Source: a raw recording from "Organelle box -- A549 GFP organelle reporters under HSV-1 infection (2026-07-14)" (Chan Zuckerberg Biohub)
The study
Live A549 human lung adenocarcinoma cells, each well with one GFP-tagged organelle marker, were left uninfected or infected with mCherry-tagged herpes simplex virus 1 at MOI 3 and imaged on a spinning-disk confocal every 3 hours.

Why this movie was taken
It is one uninfected control field (well A6) of 17 for this marker, filmed for comparison with 32 infected fields; it was not chosen for what it shows and may be uneventful. Four panels of one field: top left, GFP-tagged ATP1B3, a plasma membrane marker (maximum projection, which may not span the cells' whole depth); top right, label-free phase, one plane; bottom left, the virus's mCherry channel, one plane, with no virus added here; bottom right, Hoechst (DNA), one plane. Seven frames, at 0, 3, 6, 9, 12, 15 and 18 h after virus was added to the infected wells; 0.351 µm per pixel. Fluorescence is reduced in size and shown at gamma 0.7 with fixed contrast; the brightest parts can saturate. There is no correction for bleaching, drift or focus. Cells can move, divide or detach unseen between frames.

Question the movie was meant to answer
Without virus, what do the ATP1B3 signal, cell shape, cell number and nuclei do over 18 h, if anything?

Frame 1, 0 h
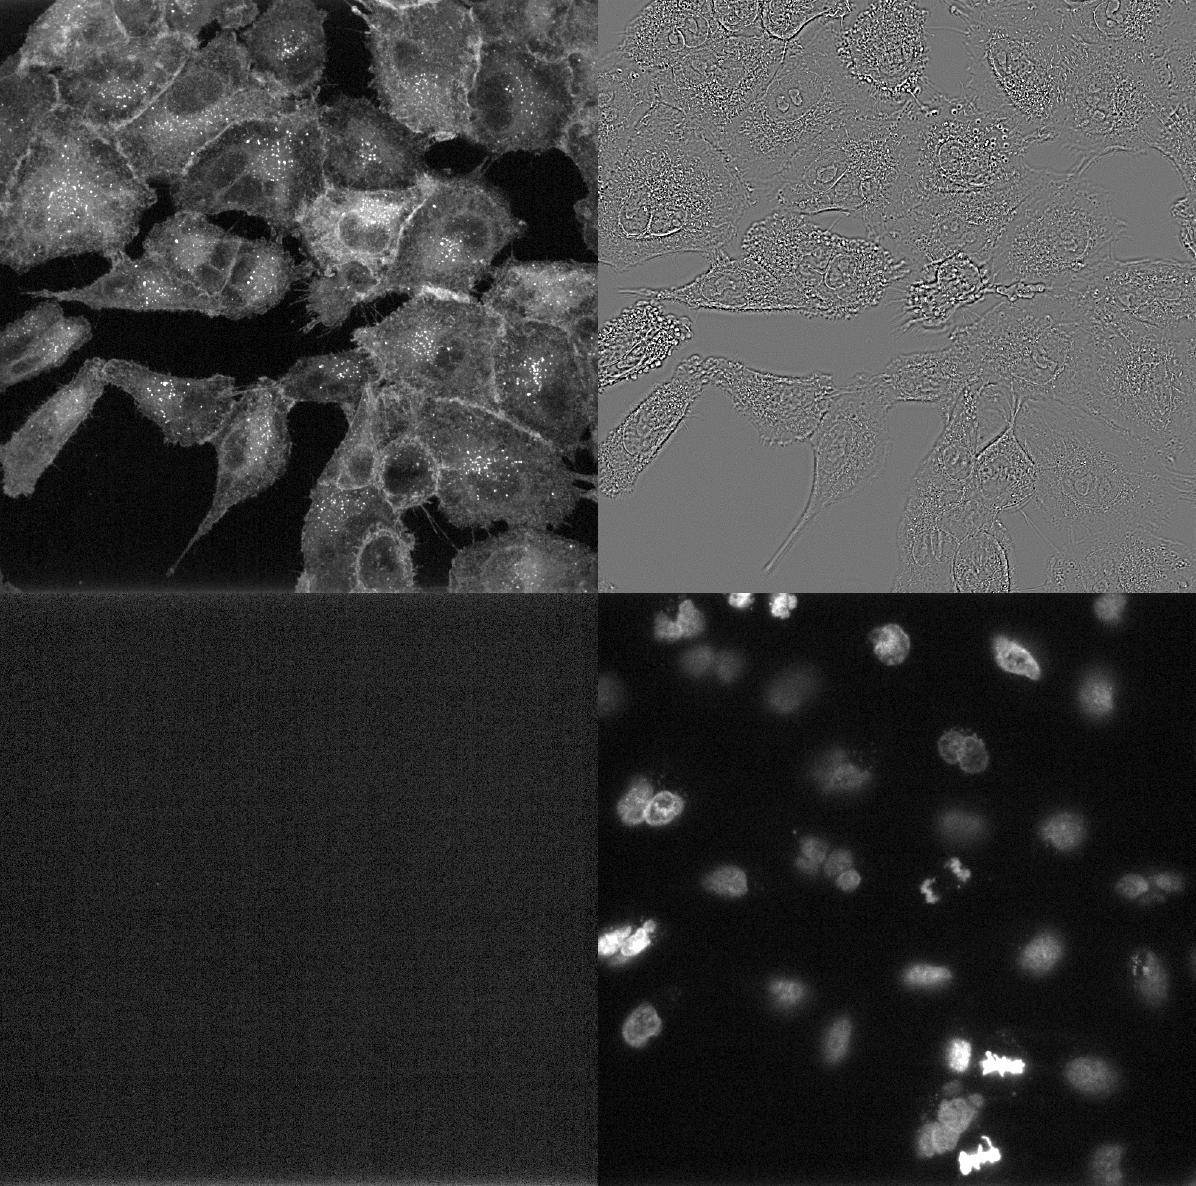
These are A549 lung adenocarcinoma cells, an epithelial-derived line that spreads, crawls and divides on the dish. The tagged protein, ATP1B3, is a β subunit of the Na⁺/K⁺-ATPase. In other work, β subunits pair with the catalytic α subunit in the ER and help it mature and reach the cell surface, where the pump exports sodium and imports potassium. The marker therefore reports surface membrane plus protein in transit. This well received no virus, so it tests what growth, crowding and repeated imaging do by themselves over 18 h.

The culture is subconfluent and proliferating. ATP1B3 outlines cell contacts, fine edge projections and a long tapering tail, while puncta cluster near many nuclei, probably endosomes, lysosomes or Golgi-derived carriers. One cell near the centre carries much more marker than its neighbours, so expression or surface load varies. Two rounded cells low in the field hold compact, bright Hoechst plates, consistent with metaphase, and a small central cell has two separated chromatin masses, consistent with anaphase. Several nuclei are lobed or clustered, suggesting abnormal or multinucleate cells before any treatment, although overlapping neighbours could contribute. The mCherry channel shows only background, as expected without virus.

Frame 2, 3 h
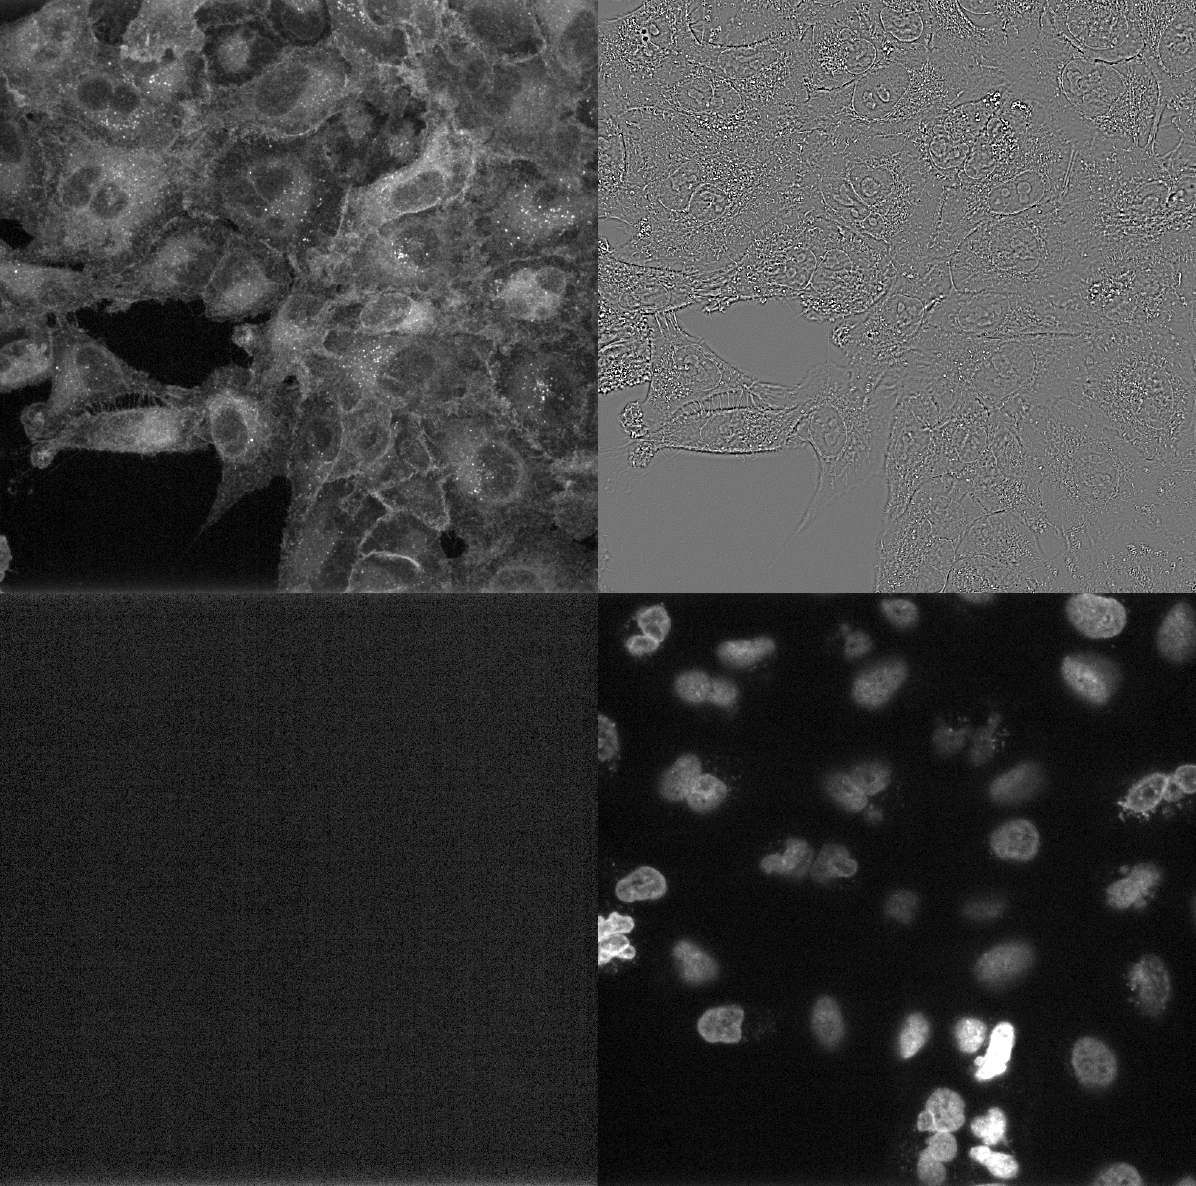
The sheet is spreading and closing its gaps while division continues. Cells have flattened and advanced, so the open spaces on the right have mostly filled, the central gap has shrunk to about half, and the cell-free area has fallen from roughly 24% to 13% of the field. This is probably actin-driven protrusion plus new cells, since no virus signal appears. At the gap's lower edge, fine ATP1B3-bearing threads link two cells, either retraction fibres or filopodial contacts.

The central anaphase cell has probably finished dividing: two dim nuclei now lie apart near its former position. The lowest metaphase plate has given way to two bright nuclei on either side of a new, strong ATP1B3 line, as expected of daughters building a contact after cytokinesis. Where the other plate was, a very dense mass now lies beside a second bright nucleus, and the rounded, ATP1B3-rimmed cell is gone. That cell has therefore probably left mitosis too, though a compact bright nucleus already stood next to it at 0 h, so which nuclei are its daughters is uncertain.

ATP1B3 puncta per covered area have fallen to about half and the signal is more diffuse in many cells. Flattening could thin and redistribute the membrane pool, but bleaching or focus could do the same, so a change in trafficking is not established.

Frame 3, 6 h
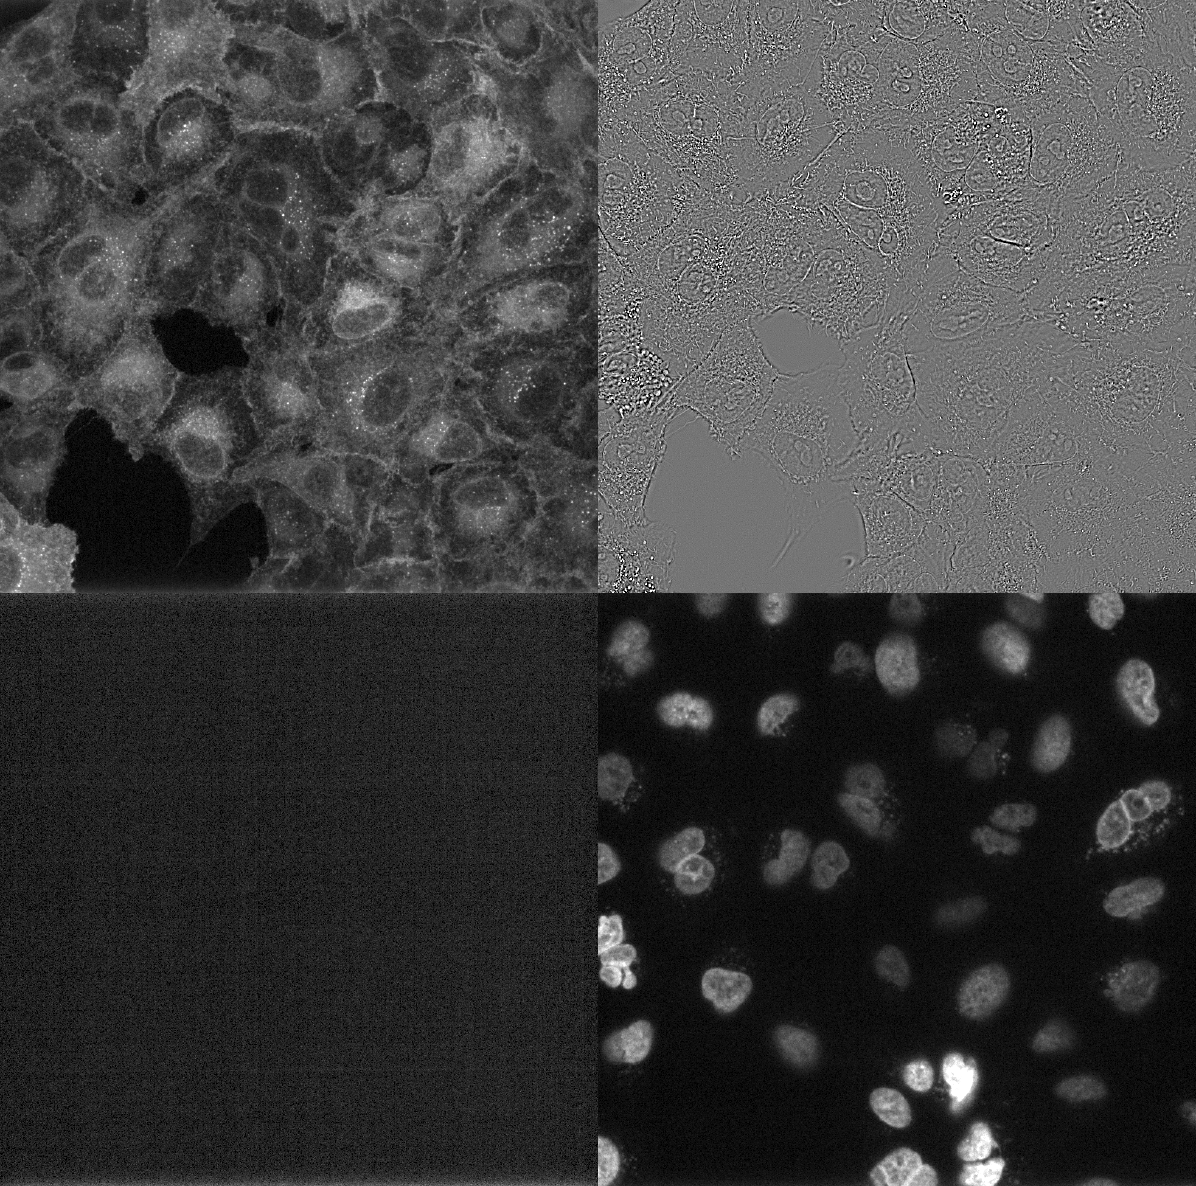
The sheet is still remodelling as cells crawl, and it is probably still dividing. Cells have closed in on the central gap, now roughly half its 3 h size, while the stretched cell below it has given up its thread-linked position. The larger open space now reaches further upward there but has lost over a third of its area overall. Neighbours are therefore rearranging, with protrusion and retraction together, rather than advancing uniformly. A strongly labelled cell has entered at the lower left corner.

Right of centre, one nucleus has apparently become two smaller, irregular ones separated by a sharp ATP1B3 line, consistent with daughters building a new contact after an unseen division.

The lowest pair of bright nuclei still lies across its shared ATP1B3 line, now less intensely stained, which supports a completed division. The very dense nucleus above them stays bright without any rounded cell around it and now has a dimmer portion, so a compact, DNA-rich or heavily dye-loaded nucleus, or two overlapping ones, fits better than a mitotic one.

Several cells show ATP1B3 haze on one side of the nucleus, probably ER–Golgi protein. No mCherry signal appears.

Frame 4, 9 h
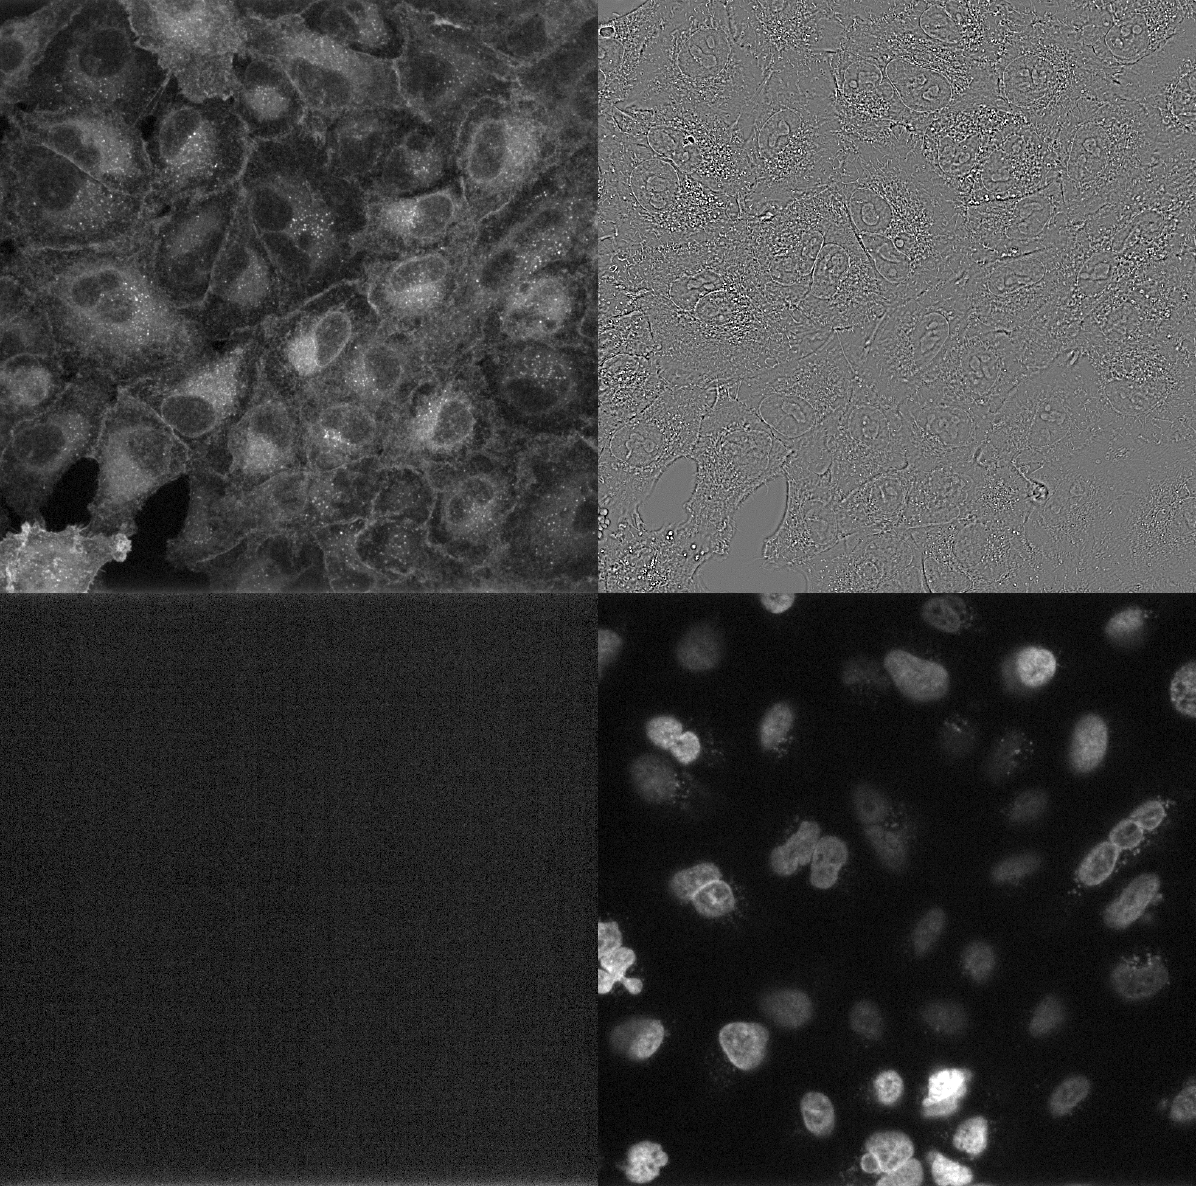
The sheet is approaching confluence: cells have sealed the central gap almost completely, leaving only a slit of about 15 µm², and reduced the larger lower-left opening from about 2,700 to 1,000 µm², mostly as two pockets. This is probably lamellipodial crawling plus added cells. The strongly labelled cell at the corner is pushing a ruffled, ATP1B3-rich edge into the remaining space. Behind the advancing edges, many neighbours now meet along thin, continuous ATP1B3 lines, as expected when opposed membranes form stable contacts.

Proliferation probably continues. A large nucleus right of the closed gap has apparently given way to two smaller ones, consistent with an unseen mitosis, though migration could mimic it. The earlier presumed daughters right of centre have moved apart and their nuclei have become smoother, supporting that division.

The three-nucleus chain has straightened without separating, and the touching pair on the left also persists, favouring multinucleate cells over chance overlap.

Juxtanuclear ATP1B3 is more concentrated in several cells, probably ER–Golgi protein, perhaps gathered as crowding narrows them. mCherry stays at background, so none of this requires virus.

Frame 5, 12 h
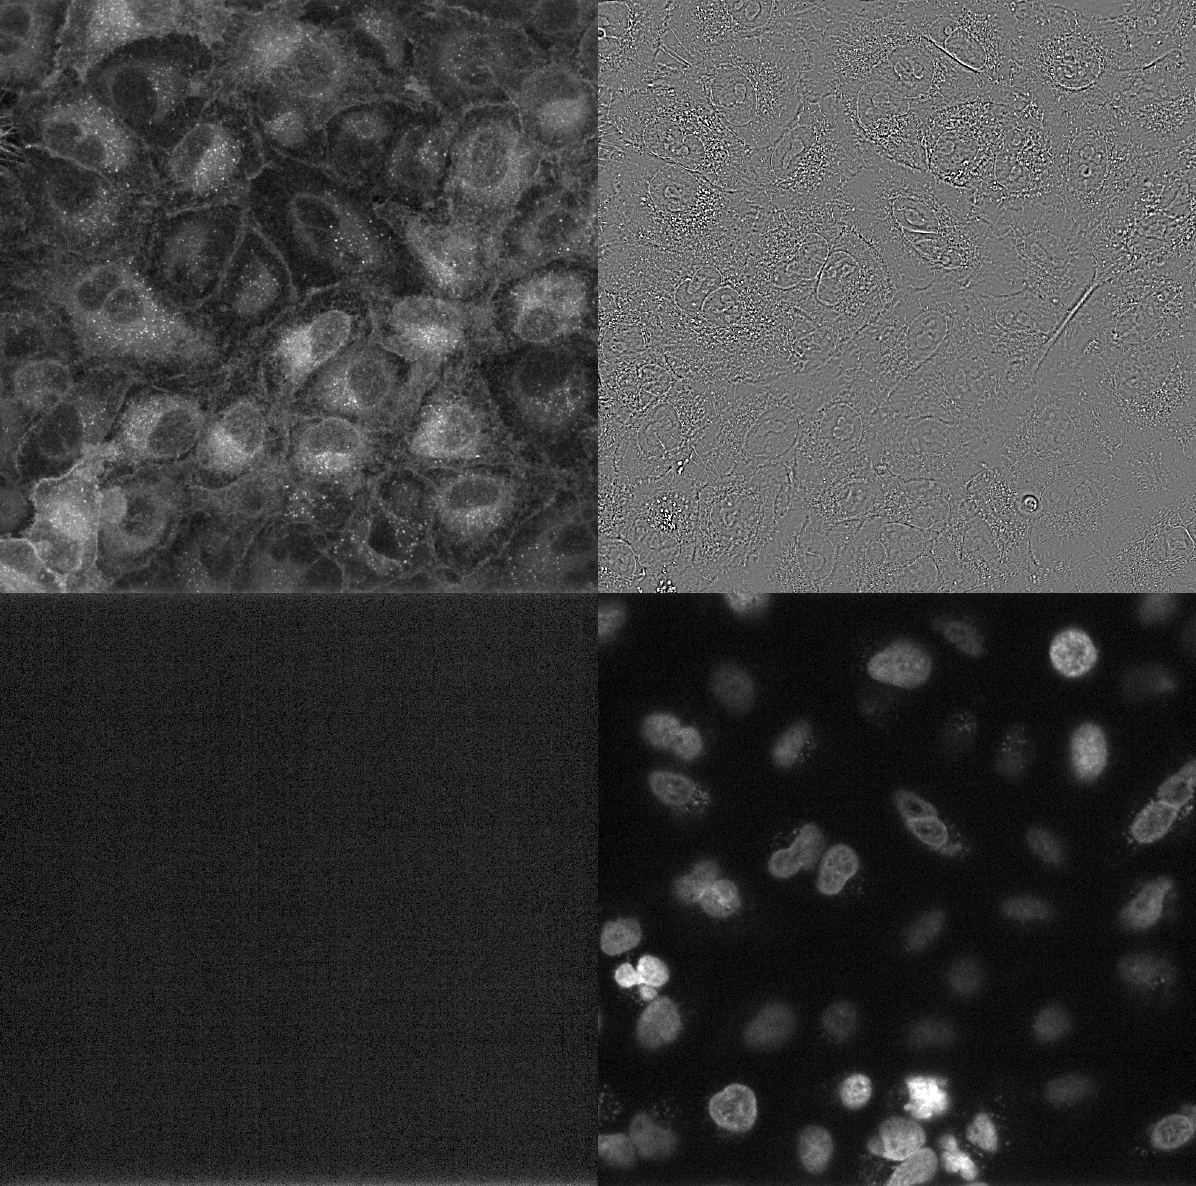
The A549 sheet has reached confluence within this field: cells have covered both lower-left pockets, so remodelling now happens mainly between touching neighbours. The strongly labelled corner cell has lost its ruffled free edge. Two ATP1B3-rich bodies now adjoin there, and two nuclei replace its lobed one, consistent with an unseen division or with a second bright cell entering.

Crowding probably narrows and thickens cells. More cells in the lower half hold ATP1B3 in a dense patch beside the nucleus, probably ER–Golgi protein. Bleaching cannot brighten these patches, yet the marker averaged over cell-covered area is still about a quarter below its 0 h level, so spreading, bleaching or loss elsewhere in the cells remains possible.

Near the centre, one ATP1B3 outline appears to enclose two touching nuclei, now sharper in this plane. They were already touching at 6 and 9 h, which supports multinucleation. A round, coarsely textured nucleus at upper right could be entering prophase. The densest nucleus low in the field and one of the lower pair have become more ragged, perhaps through damage or overlap, though no death is visible. mCherry remains at background.

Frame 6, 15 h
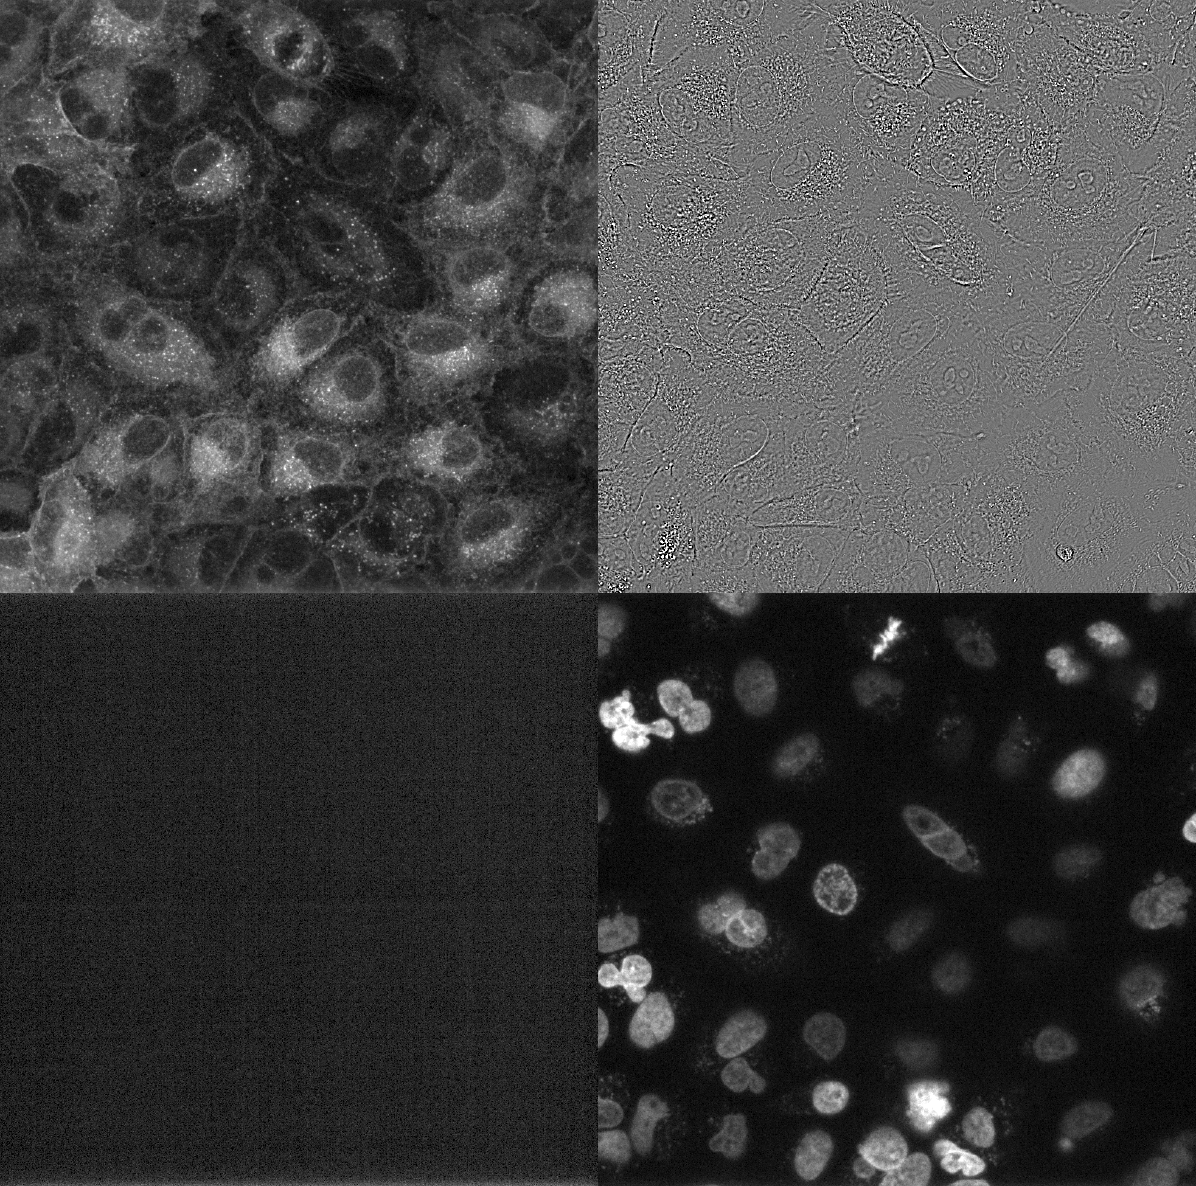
The confluent A549 sheet is still cycling, so contact with neighbours has not stopped proliferation. Near the top, a cell has aligned its chromosomes into a dense metaphase plate, replacing the large interphase nucleus there at 12 h. ATP1B3 is excluded from the plate and bright around it, probably on internal membranes and the surface of a partly rounded cell.

The coarse, round nucleus at upper right has given way to two smaller ones, supporting the prophase reading and a division completed within 3 h. A central nucleus now looks speckled with a bright rim, perhaps early chromatin condensation, although sharper focus could contribute.

A bright, multilobed nucleus has appeared at the upper left edge, probably carried in by a migrating cell. The enclosed central pair stays together, strengthening the multinucleate interpretation. The ragged, dense nuclei low in the field persist without clear breakup, so damage there has not visibly progressed to death. Juxtanuclear ATP1B3 remains strong in many cells, and no mCherry signal appears.

